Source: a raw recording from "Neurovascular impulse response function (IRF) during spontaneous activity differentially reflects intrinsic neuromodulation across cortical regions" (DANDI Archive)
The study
The authors image the dorsal cortex of awake, head-fixed mice through a wide-field microscope during spontaneous activity, recording neuronal calcium, a neuromodulator (norepinephrine or acetylcholine) and blood oxygenation together, with pupil, whisking and body movement. They ask whether the coupling between neuronal activity and blood vessels depends on neuromodulation and arousal, and whether it differs across regions.

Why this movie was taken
It is one of many resting-state runs, here in a female Thy1-jRGECO1a mouse with the acetylcholine sensor; no stimulus. One hemisphere, front up, midline at right. Four simultaneous panels, brighter meaning more, left to right: neuronal calcium (jRGECO1a dF/F), acetylcholine (GRAB-ACh dF/F), total hemoglobin change (blood volume), deoxyhemoglobin change. Vessel outlines or dimming in the first two panels can be artefacts. Processed change-from-baseline images, smoothed, two averaged per frame (0.2 s per frame), 0 to 37.4 s, excerpted from a longer run; single cells are not resolved; no spatial scale. Pupil (run median 0.23) is 0.23 to 0.29 until about 24 s, peaks at 0.37 near 28 s; whisking is highest at about 9 to 23 s.

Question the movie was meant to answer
How do calcium, acetylcholine and the two hemoglobin signals vary over time and across the cortex, and how do they relate to each other and to pupil and whisking?

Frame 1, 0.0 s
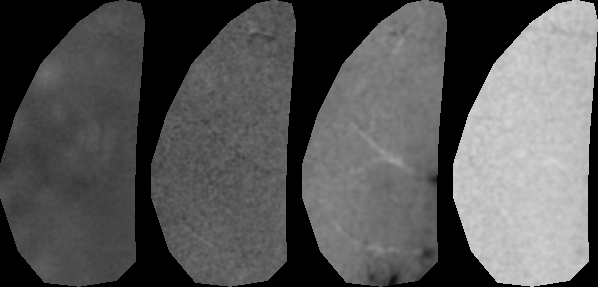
The dorsal cortex of an awake mouse is idling in a fairly quiet moment, with weak, patchy activity. In Thy1 mice jRGECO1a is carried mainly by excitatory pyramidal neurons, so its signal pools the calcium of many cell bodies, dendrites and axons near the surface. GRAB-ACh reports acetylcholine, released in cortex largely by basal forebrain axons whose firing typically rises with arousal and whisking. Active neurons and their neighbours, together with neuromodulators, set arteriole diameter. Dilation usually raises total hemoglobin within a second or two, and the extra flow washes out deoxyhemoglobin. The run asks how tightly these steps stay linked as arousal drifts without a stimulus.

Here calcium is low, apart from a faint focus at the anterolateral edge and weak mottling in central cortex, so small local populations are active rather than the whole hemisphere. Acetylcholine is modest and nearly even, with the pupil slightly above its run median. Blood volume is near baseline across the tissue, higher along a branching surface vessel that runs toward the midline. Deoxyhemoglobin is uniform and looks high only because most of its display range lies below baseline; it is about 0.6 µM under baseline, so the blood is near its usual oxygenation and no large flow change is under way.

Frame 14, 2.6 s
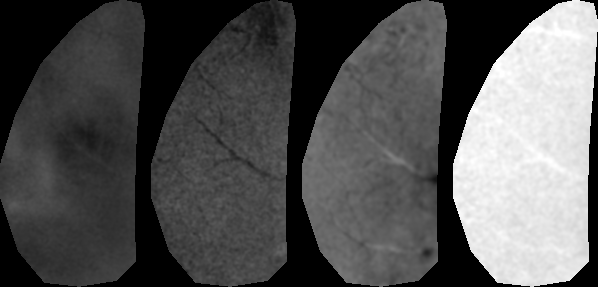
A brief pair of activity pulses recruits most of the hemisphere, and the blood supply rises slightly, then falls back. Pyramidal neurons in central-medial and posterior cortex fire together at 0.2 s. The central-medial patch fades first, leaving posterior cortex active at 0.4 to 0.6 s, then both rise again at 0.8 to 1.0 s with a strong anterolateral focus and fall by 1.4 s. Acetylcholine rises modestly with both pulses, most at the front, then drops below its starting level, though pupil size barely changes.

Blood volume is highest, along the branching surface vessels and in tissue, from about 0.4 to 1.2 s, and deoxyhemoglobin dips until about 1.4 s, as expected if arterioles dilate and inflow increases. Blood volume then falls and deoxyhemoglobin climbs by about 3 µM across the whole hemisphere by 2.6 s, so inflow has probably dropped while neurons keep consuming oxygen. Such uniformity suggests a shared vasomotor or systemic drive. A lateral calcium patch at 1.4 to 1.8 s fills no visible arterioles, although blood volume falls less there, so a weak local response is possible. Vessel lines in the acetylcholine signal reverse as deoxyhemoglobin does, so they are probably residual blood absorption rather than transmitter release.

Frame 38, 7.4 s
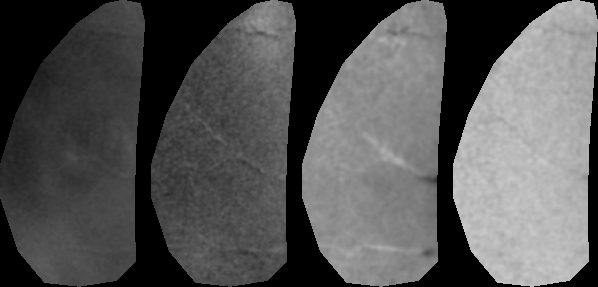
The hemisphere's blood supply is swinging up and down as a whole, while neuronal activity comes in brief, small pulses. Deoxyhemoglobin is high from 2.8 to 3.6 s, falls by 4.8 s, is high again at 6.4 to 6.6 s and falls steeply by 7.4 s. Blood volume runs roughly opposite and leads by about 0.4 s, highest at 4.2 and 7.4 s. Arterioles are probably dilating and constricting together, with fresh inflow clearing deoxyhemoglobin; the repeat supports the shared drive proposed earlier.

Pyramidal neurons in central-medial and posterior cortex flash together at 3.2 s. Activity then shifts among lateral and posterolateral patches and flares at 5.8 s in a strong anterolateral band with a weaker frontal patch. Each blood-volume crest follows a pulse by one to one and a half seconds, a plausible neurovascular delay, but it spreads across the whole hemisphere rather than over the active sites. Calcium also predicts blood volume only weakly over these seconds, so local firing alone explains the swings poorly.

Acetylcholine varies most at the medial frontal pole, jumping at 3.2, 6.2 and 7.2 s, with or just after calcium pulses. Deoxyhemoglobin there is steady or rising at the first two jumps, so absorption does not explain them and release is likely, although the pupil barely changes.

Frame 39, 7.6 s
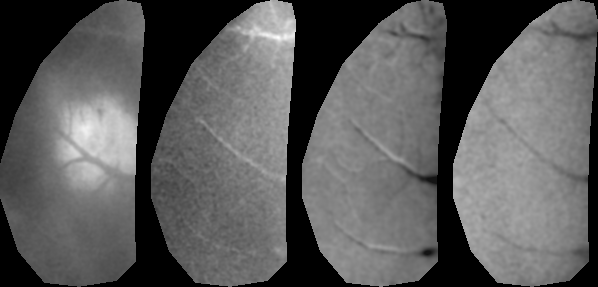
A large population of pyramidal neurons in central-medial cortex suddenly fires together. jRGECO1a calcium, low across the hemisphere at 7.4 s, jumps by about 10% within 0.2 s across a broad territory reaching the midline, strongest just anterior to the branching vessel, with a smaller rise elsewhere. The position suggests limb and trunk sensorimotor cortex, and body movement is a plausible trigger. Paired bright and dark edges along the vessel in the blood-volume signal hint at tissue shift. The dark branches across the patch are vessels masking fluorescence, not silent cells.

Acetylcholine rises across the hemisphere, most in medial and frontal cortex and least laterally, with a small extra rise over the active patch. The broad part fits diffuse basal forebrain recruitment. The extra may be partly calcium-indicator light, since in a similar two-fluorophore microscope jRGECO1a supplied about 3 to 9% of the GRAB-ACh signal [PMC11177117]. The bright vessel lines are probably residual blood absorption.

Deoxyhemoglobin drops by a further 2 µM nearly everywhere and blood volume dips slightly. So fast and widespread a change is unlikely to be a response to this burst; the ongoing swing or movement is likelier. Any local dilation should follow within a second or two.

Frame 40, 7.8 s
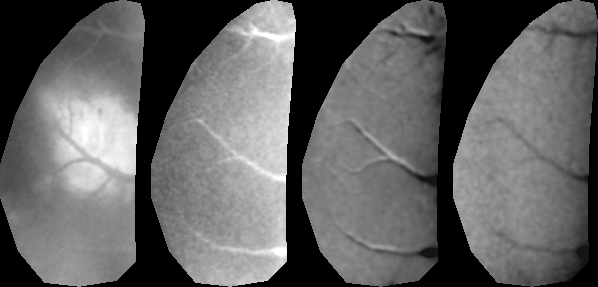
Acetylcholine release now climbs across the hemisphere while the central-medial pyramidal neurons stay active. The calcium patch persists and widens anterolaterally, and calcium elsewhere rises moderately, including in posterior cortex, so a strong local burst now sits on broader recruitment.

GRAB-ACh brightens in the tissue between vessels too, most in medial cortex, with frontal cortex still high and the lateral edge lowest. Most of this rise extends far beyond the patch, which supports basal forebrain axons being recruited widely, probably by the same arousal or movement event; a small excess over the patch persists and may include calcium-indicator light. The rise is spread over the two steps since 7.4 s, beginning with the calcium jump, so the order does not show which came first. The brightening vessel lines remain suspect.

No clear local dilation shows yet: blood volume dips slightly in the tissue and is darkest where the large vessels reach the midline, while deoxyhemoglobin falls further. Brain shift or squeezed veins during movement could explain this; the neurovascular response is probably still to come.

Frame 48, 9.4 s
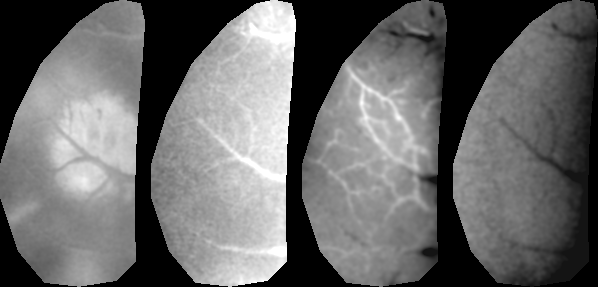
The expected vascular response arrives: surface arterioles dilate, first over the active territory, then more widely. Central-medial calcium dips at 8.0 s, surges to its peak by 8.6 to 8.8 s and fades by 9.2 s without ending, so the pyramidal neurons fire in repeated bouts, perhaps with continuing movement. Calcium elsewhere rises, with small posterolateral and posterior foci.

Blood volume marks a looping network over the patch at 8.4 s, about 0.8 s after calcium first jumped. By 9.4 s it is strong and extends to the anterolateral edge and into lateral and posterior cortex. These loops are probably pial arterioles; the straighter vessel reaching the midline, prominent earlier, is probably a vein, and its deoxyhemoglobin falls. The spread beyond the patch could reflect dilation conducted along vessel walls, wider neuronal activity or arousal.

Deoxyhemoglobin falls hemisphere-wide, most medially, suggesting inflow exceeds oxygen use. Acetylcholine, after a brief dip, climbs highest frontally and medially, so it may contribute to dilation, but its map does not match the arteriolar pattern. At the calcium peak it stands about 1.5% higher over the patch than in medial cortex ahead or behind; this could be local release or calcium-indicator light.

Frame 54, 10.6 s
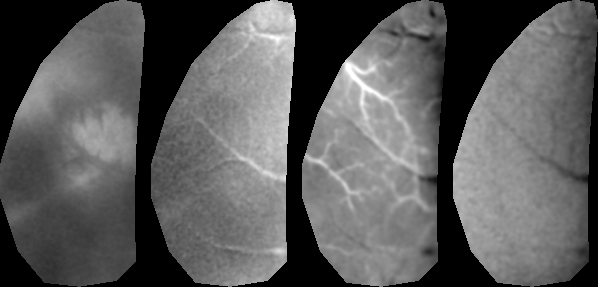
The active territory is winding down, while dilation persists upstream in its supplying arterioles. Central-medial pyramidal neurons stay active, but their calcium weakens and contracts, in both the patch and the rounded lobe behind the vessel, and posterior cortex goes quiet by 10.6 s. An anterolateral focus flares at 9.6 s and lingers; a small posterolateral focus, perhaps whisker-related, peaks by 9.8 s and fades.

Blood volume strengthens in the anterolateral arteriolar trunk and the branch entering from the lateral edge, while finer medial branches fade. This fits dilation conducted upstream toward feeding arteries, though the new foci near these trunks could contribute.

Deoxyhemoglobin climbs back across the hemisphere, so inflow no longer outpaces oxygen use as strongly, although the trunks remain full. It stays low in the probable vein at the midline, as expected if well-oxygenated blood is still draining.

Acetylcholine declines, especially laterally and posteriorly, despite strong whisking, and stays highest frontally and medially. Rising deoxyhemoglobin may exaggerate this decline, since the vessel lines fade with it.

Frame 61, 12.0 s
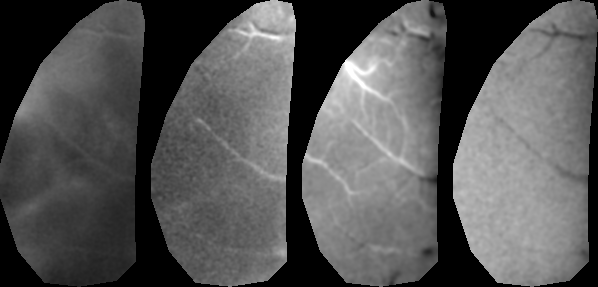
The central-medial pyramidal neurons fall quiet, and arterioles over them begin to constrict back while the feeding trunks stay dilated. Patch calcium holds until about 11.0 s, then falls quickly and is nearly gone by 12.0 s. The anterolateral focus and a narrow posterolateral strip dim but persist, so activity is now mainly lateral, perhaps driven by the ongoing whisking.

Blood volume drains first from the fine medial and posterior branches. The anterolateral trunk and surrounding tissue stay full, through slow relaxation or continued local firing. The probable midline vein remains prominent while the loops fade, as expected if blood is passing downstream. Deoxyhemoglobin rises elsewhere but falls in a frontal vessel, probably another vein receiving oxygen-rich blood.

Acetylcholine flickers up medially at 11.0 s, together with a small rise in anterolateral calcium, then declines, keeping its frontal maximum. Tissue deoxyhemoglobin is flat and blood volume rises at that moment, so absorption is an unlikely cause and a brief release is plausible. The frontal vessel line brightens as its deoxyhemoglobin falls, strengthening the artefact reading for vessel lines.

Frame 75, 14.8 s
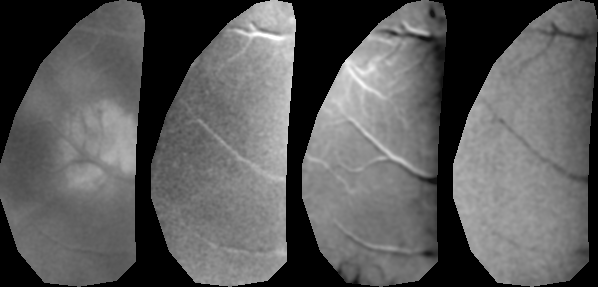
The central-medial pyramidal neurons fire together again, in the same territory as at 7.6 s. After weak, brief rises at 12.8 to 13.2 and 13.8 s, their calcium is low at 14.4 s and strong by 14.8 s, reaching the midline with a rounded lobe behind the branching vessel. The recurring shape points to one functional network, probably limb and trunk sensorimotor cortex engaged by another movement. Anterolateral cortex becomes more active between 13.2 and 14.2 s, then dims as the medial burst begins.

Acetylcholine holds near the level of 12.0 s with brief flickers, the clearest at 13.2 and 13.8 s, and rises again by 14.8 s, most frontally and medially, without a matching patch. Deoxyhemoglobin falls hemisphere-wide at 13.8 and 14.8 s, so absorption or movement may contribute.

The anterolateral arteriolar trunk keeps losing its excess blood volume, while the probable midline vein stays prominent. No arteriolar loops have refilled over the patch; after the earlier burst this took about 0.8 s. Midline darkening and paired vessel edges probably reflect tissue shift, consistent with movement.

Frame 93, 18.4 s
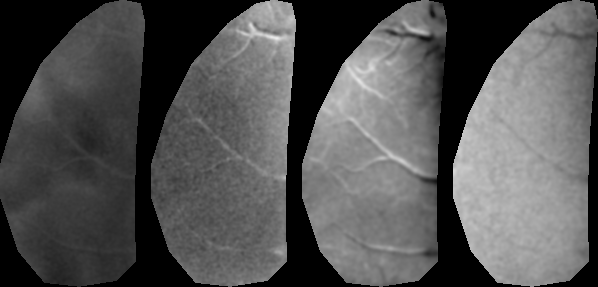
The central-medial network fires a second, shorter series of bouts and then falls silent, and its vessels respond briefly. Pyramidal-neuron calcium peaks near 15.2 s, rebounds at 16.6 s and fades as frontal, lateral and anterolateral populations flare near 16.8 s and anterolateral cortex again at 17.8 s. By 18.4 s the whole hemisphere is quiet and the former patch is its dimmest area, perhaps reflecting inhibition or reduced excitability after the burst.

Arteriolar loops refill over the patch by 16.0 s, roughly a second after the burst began, so local coupling repeats. They look fainter than after the first burst, thin out and remain only faintly visible at 17.8 s, as expected after shorter firing. Deoxyhemoglobin falls from 14.8 s to a low at 15.6 s, beginning before the loops appear, then mostly rises hemisphere-wide, so a shared drive still accompanies the local response.

Acetylcholine is highest at 15.8 and 16.8 s, outlasting peak calcium, then falls, staying highest frontally and medially. Its second maximum and the frontal and lateral flare coincide with a whisking peak (16.5 to 18 s), and whisking drops as the cortex goes quiet, so whisking or the arousal behind it may sustain this later phase. The pupil widens slightly, from 0.23 to 0.29.

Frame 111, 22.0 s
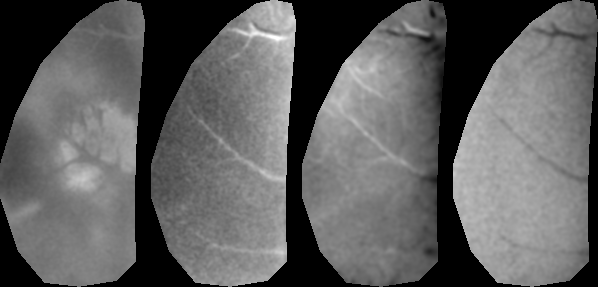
The cortex goes from near silence through scattered and then diffuse activity to a third strong central-medial burst. Pyramidal-neuron calcium is lowest around 18.8 to 19.0 s, flares in frontal and anterolateral cortex at 19.4 s, rises broadly but modestly at 20.2 to 21.0 s, then collapses by 21.4 s except for the posterolateral strip. The central-medial network starts at 21.8 s and by 22.0 s fires in its familiar shape, most strongly in the rounded lobe behind the branching vessel. The patch was again dim just 0.6 s earlier, so my suggestion of lasting reduced excitability is weakened; rapid switching of shared input fits better.

Blood volume changes little until 21.0 s, then rises hemisphere-wide by 21.2 to 21.4 s with only faint arteriolar loops, about a second after the broad wave began. Coupling plausibly explains this rise. The blood-volume rise fades at 22.0 s, too early to reflect the new burst.

Acetylcholine rises diffusely with both the broad wave and the burst, stays highest frontally and medially and dips between them, while the pupil changes little. Deoxyhemoglobin is low at 20.2 and 22.0 s, so absorption may exaggerate these rises.

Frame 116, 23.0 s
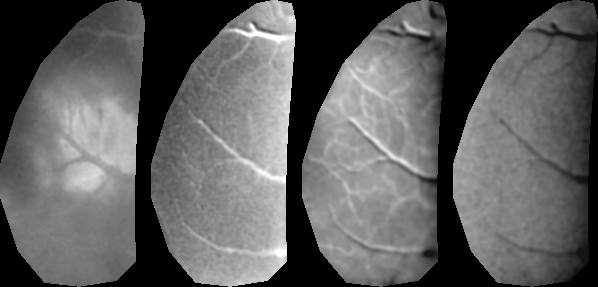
Arterioles dilate in response to the third burst, and the central-medial pyramidal neurons keep firing throughout. Their calcium strengthens and holds, with a brief dip near 22.6 s. It spreads anterolaterally and into a small lateral crescent, while the posterolateral strip fades.

Blood volume first fills a branch from the lateral edge by 22.2 s, then the pial loops by 22.8 s, roughly a second after burst onset, so the delay repeats a third time. By 23.0 s the loops extend well into lateral and posterior cortex, where calcium is only moderate, so conducted dilation or a shared drive probably adds to local coupling.

Deoxyhemoglobin rebounds slightly at 22.6 s, then falls steeply, most medially and in the oblique and posterior vessels. The filled loops leave almost no deoxyhemoglobin trace, supporting arterioles for the loops and veins for these darkening vessels.

Acetylcholine stays highest medially and frontally. It rises with burst onset until 22.2 s, before the loops fill, holds or dips slightly to 22.8 s and steps up again at 23.0 s. The early rise is well placed to assist dilation, but vessel lines brighten as deoxyhemoglobin drops, so part of the last step may be absorption.

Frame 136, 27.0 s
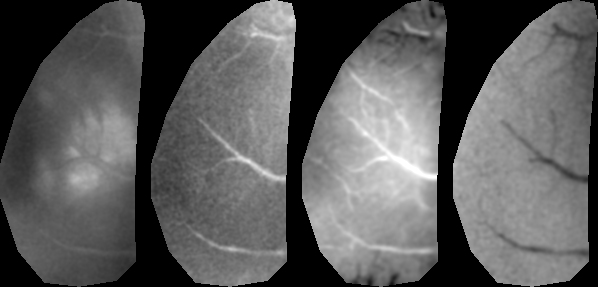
The central-medial pyramidal neurons sustain their longest bout so far, then begin to fall off quickly while their blood supply stays raised. Their calcium is near its peak from 24.4 to 25.6 s, with posterior cortex joining and small lateral and posterolateral foci at 25.0 to 25.6 s, while the lateral edge ahead of them stays low. It dips at 26.2 s, recovers to 26.8 s and has roughly halved by 27.0 s, in both the patch and the rounded lobe.

Arteriolar loops are widespread at 23.6 s, hold until about 26.2 s and lose contrast by 27.0 s. By then blood volume is diffuse across medial tissue and high in the oblique vein, as expected when sustained dilation also fills capillaries and veins. Frontal blood volume falls, so the late response is regional.

Deoxyhemoglobin rebounds at 23.6 s, reaches its lowest at 26.6 s with the last strong pulse of firing, then recovers quickly in tissue but not in veins, which probably still drain oxygen-rich blood.

Acetylcholine is raised until 26.6 s, apart from a dip near 26.2 s, then declines as the pupil approaches its recorded peak, so pupil size and acetylcholine do not track moment by moment here.

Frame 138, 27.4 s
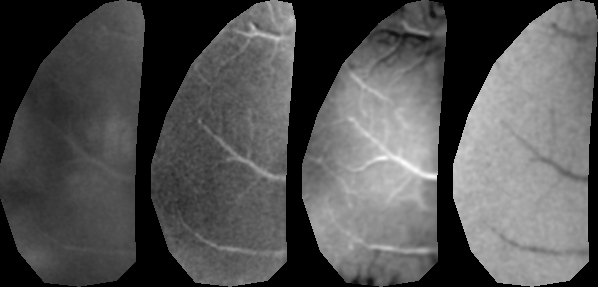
Firing in the third central-medial burst collapses, and the blood supply it raised is already unwinding. Pyramidal-neuron calcium drops sharply within 0.2 s, in both the medial patch and the rounded lobe, and only a faint medial trace remains by 27.4 s. In mouse visual cortex jRGECO1a takes about 0.4 s to fall by half after a stimulus ends [PMC4846379], so the neurons probably stopped nearly together, through lost shared input or inhibition. Calcium falls elsewhere too, with a slight rise at the lateral edge by 27.4 s.

Blood volume remains highest over medial tissue and in the oblique vein but is falling in both, and it declines further posteromedially and in frontal cortex, where the vessels darken, suggesting constriction there. Deoxyhemoglobin climbs hemisphere-wide and now recovers in the veins, so inflow is probably falling.

Acetylcholine declines steeply in frontal and medial cortex and little along the already low lateral edge, keeping its frontal maximum. Frontal vessel lines stay bright as blood volume falls, consistent with reduced absorption. The pupil is still nearing its peak, so it outlasts this cortical burst.

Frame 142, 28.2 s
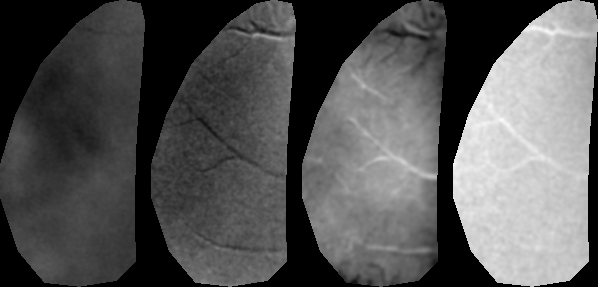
The blood supply is unwinding: inflow falls while tissue keeps using oxygen, and oxygen-poor blood now drains through the veins. Deoxyhemoglobin climbs hemisphere-wide, and the oblique vein turns from oxygen-rich to oxygen-poor, first at its lateral end at 28.0 s while the midline end lags, then along most of its length with its curved tributary by 28.2 s. This order fits drainage toward the midline and strengthens the vein identification. Blood volume falls over medial tissue and in these veins, as expected when upstream arterioles constrict.

The central-medial pyramidal neurons fire once more at 27.8 s, in their familiar patch and lobe, then fade by 28.2 s to leave slight activity at the lateral edge. Deoxyhemoglobin rises straight through this brief bout, so the shared vascular decline dominates.

Acetylcholine rises briefly with this bout at 27.8 s although deoxyhemoglobin is climbing, so that flicker is probably release. It otherwise falls, most at the frontal pole where it was highest, although the pupil is near its peak. Its vessel lines reverse to dark as the veins gain deoxyhemoglobin, so absorption probably exaggerates the fall.

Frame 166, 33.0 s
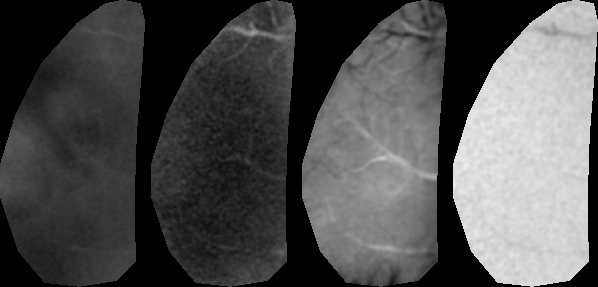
The cortex settles into a quiet state: the central-medial pyramidal neurons stay near silent, acetylcholine drains away from most of the tissue and blood oxygenation makes a smaller swing. jRGECO1a shows no new strong burst, only weak lateral activity, with modest frontal and anterolateral rises at 29.8 to 31.6 s. The former patch is among the dimmest areas at 29.8 s.

Deoxyhemoglobin peaks hemisphere-wide at about 29.2 s, eases by 31 to 32 s, then climbs again by 33.0 s. With no strong burst before the dip, a shared vascular drive probably continues. The oblique vein clears its oxygen-poor blood between 29.8 and 30.6 s along its length. Medial blood volume declines only slowly, as expected if venous volume relaxes late; frontal tissue stays near baseline.

Tissue GRAB-ACh reaches its low by 29.2 s and stays there, although deoxyhemoglobin then falls and should brighten it, so the decline is probably real, consistent with waning arousal. The frontal pole is an exception: acetylcholine rises there from 30.4 s to a brief peak at 31.0 to 31.2 s, with the modest frontal calcium rise and little deoxyhemoglobin change, so a small local release is plausible. Frontal vessel lines turn bright as the veins lose deoxyhemoglobin, as absorption predicts.

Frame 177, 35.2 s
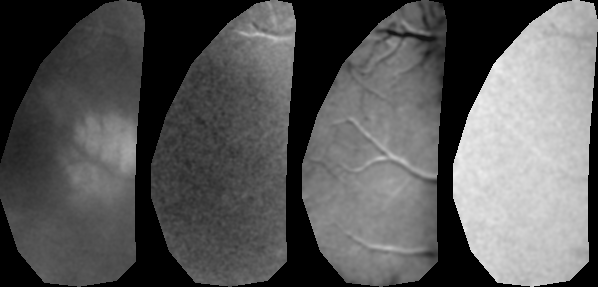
The central-medial network breaks about seven seconds of quiet with a fourth strong burst, in its familiar patch and rear lobe. Before it, pyramidal-neuron activity moves among lateral (33.4 s), frontal (34.0 to 34.6 s) and small lateral (34.8 s) populations, while the patch sinks to its dimmest at 34.4 to 34.8 s. Such a deep trough just before firing again argues against lasting depression; withdrawn shared drive or active inhibition that suddenly lifts is likelier. The burst falls outside the strongest whisking, so body movement remains the better guess for the trigger.

Acetylcholine stays low until 34.8 s. It then rises at the frontal pole from 35.0 s, as the burst begins, and by 35.2 s in medial and, more weakly, posterior cortex, but not along the lateral edge. The frontal rise is too large for the small deoxyhemoglobin change there, so it is probably mostly real release and supports an arousal or movement event recruiting basal forebrain axons; the weaker rise elsewhere could be partly absorption.

The vessels have not yet responded: medial blood volume is slightly lower and no arteriolar loops have filled. Paired edges along the veins again suggest tissue shift with movement.

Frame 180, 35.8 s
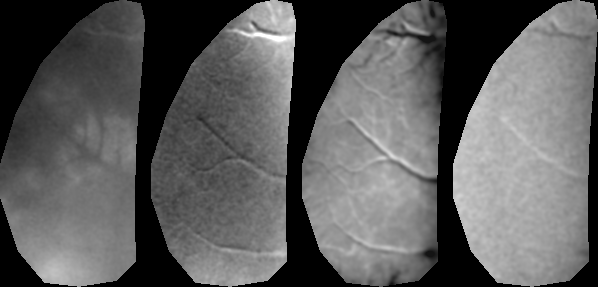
Arterioles refill for a fourth time, while posterior cortex joins the central-medial network in firing. Pyramidal-neuron calcium in the patch and rear lobe holds to 35.4 s, drops by 35.6 s and partly recovers by 35.8 s. Posterior calcium rises broadly and now exceeds the patch, strongest at the posterolateral edge, probably in visual areas, while frontal cortex stays low. Unlike in the third burst, central-medial firing is brief at first.

Pial loops appear faintly over the patch at 35.6 s and spread into posterior cortex by 35.8 s, within a second of burst onset, so the coupling delay repeats. Frontal blood volume rises much less than posterior blood volume, so dilation is regional.

Deoxyhemoglobin falls hemisphere-wide from 35.2 s, before the loops are clear, again suggesting a shared inflow or movement component. The oblique vein stays higher than the tissue, as expected if it still drains older, oxygen-poor blood.

Acetylcholine climbs most frontally and medially, and also posteriorly. The oblique vein darkens in GRAB-ACh where its deoxyhemoglobin lags, supporting absorption there, and falling tissue deoxyhemoglobin may inflate the rise.

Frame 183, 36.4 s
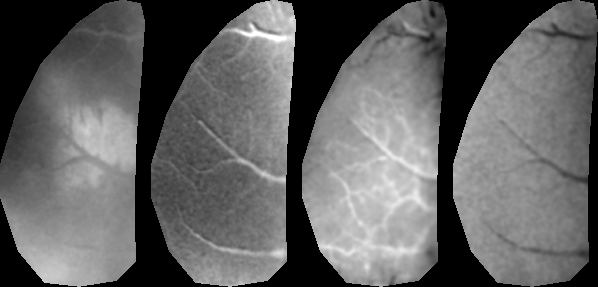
The central-medial pyramidal neurons fire a second, stronger bout while their arterioles are still dilating to the first. Their calcium dips slightly at 36.0 s, jumps by 36.2 s and strengthens by 36.4 s in the patch, rear lobe and an anterolateral extension, and posterior cortex strengthens with them.

Pial loops fill steadily from 36.0 s, before this rebound, and by 36.4 s spread widely through lateral and posterior cortex. They probably answer the burst's first bout at about 35.2 s and the posterior activity, with conducted dilation or shared drive adding reach.

Deoxyhemoglobin falls hemisphere-wide, as expected if inflow exceeds oxygen use. The oblique vein clears first from its junction with the curved tributary to the midline, and its lateral stretch only by 36.4 s. Oxygen-rich blood probably enters through medial tributaries first, so a lateral-first order is not general.

Acetylcholine dips, then rises again, most frontally and medially. Its vessel lines brighten as the veins lose deoxyhemoglobin, so absorption probably inflates part of the rise.

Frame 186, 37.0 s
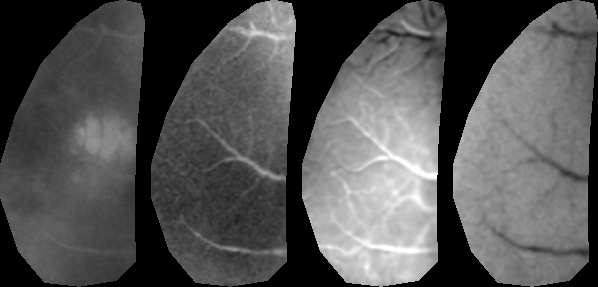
The fourth burst contracts to its core while the blood it recruited spreads from arterioles into tissue and veins. Pyramidal-neuron calcium fades first in posterior cortex and the rear lobe by 36.6 s, then in the anterolateral extension, leaving by 37.0 s a weakened patch just ahead of the oblique vein. Widespread input has probably ended while the central-medial network is still driven or excites itself.

Blood volume keeps rising to 36.8 s as calcium falls, the expected lag, and then starts to ease. It becomes diffuse over medial and posterior tissue by 36.6 s, and the oblique and posterior veins fill as the pial loops lose contrast. Venous filling comes sooner than in the third burst, perhaps because inflow was already rising. Frontal blood volume rises only a little, so the response remains regional.

Deoxyhemoglobin stays low with little further change, and veins remain oxygen-rich.

Acetylcholine falls everywhere, almost to baseline posteriorly and laterally and less completely at the front, which stays highest. With deoxyhemoglobin steady, waning release is plausible, although rising blood volume could absorb some fluorescence posteriorly.

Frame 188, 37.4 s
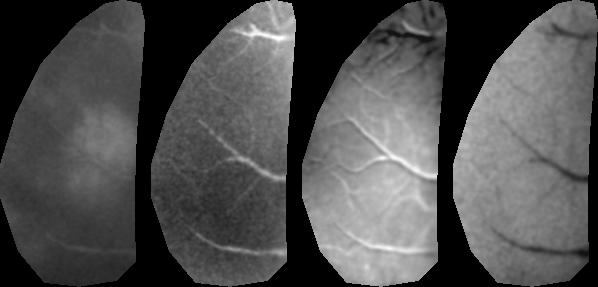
The fourth burst breaks up and weakly restarts while the blood volume it raised begins to recede. Pyramidal-neuron calcium falls hemisphere-wide by 37.2 s, leaving only a dim central-medial patch. By 37.4 s it recovers modestly, in a softer, broader patch and again in the rear lobe. Because the core nearly stops and the rear lobe returns with it, my suggestion of a self-exciting core is weakened; fluctuating shared input to the whole network fits better.

Blood volume declines little to 37.2 s, then falls over tissue everywhere and in the oblique vein too, which is still well above its level before the burst. Arterioles are probably constricting while the veins begin to empty. Frontal vessels darken further. Deoxyhemoglobin barely changes and the veins stay oxygen-rich, so the earlier inflow is still draining.

Acetylcholine rises slightly in frontal and medial tissue with the calcium rebound. Renewed release is plausible, but falling blood volume could also unmask fluorescence. Across the movie, local bursts repeatedly precede dilation by about a second, on top of hemisphere-wide swings that local firing alone does not explain.

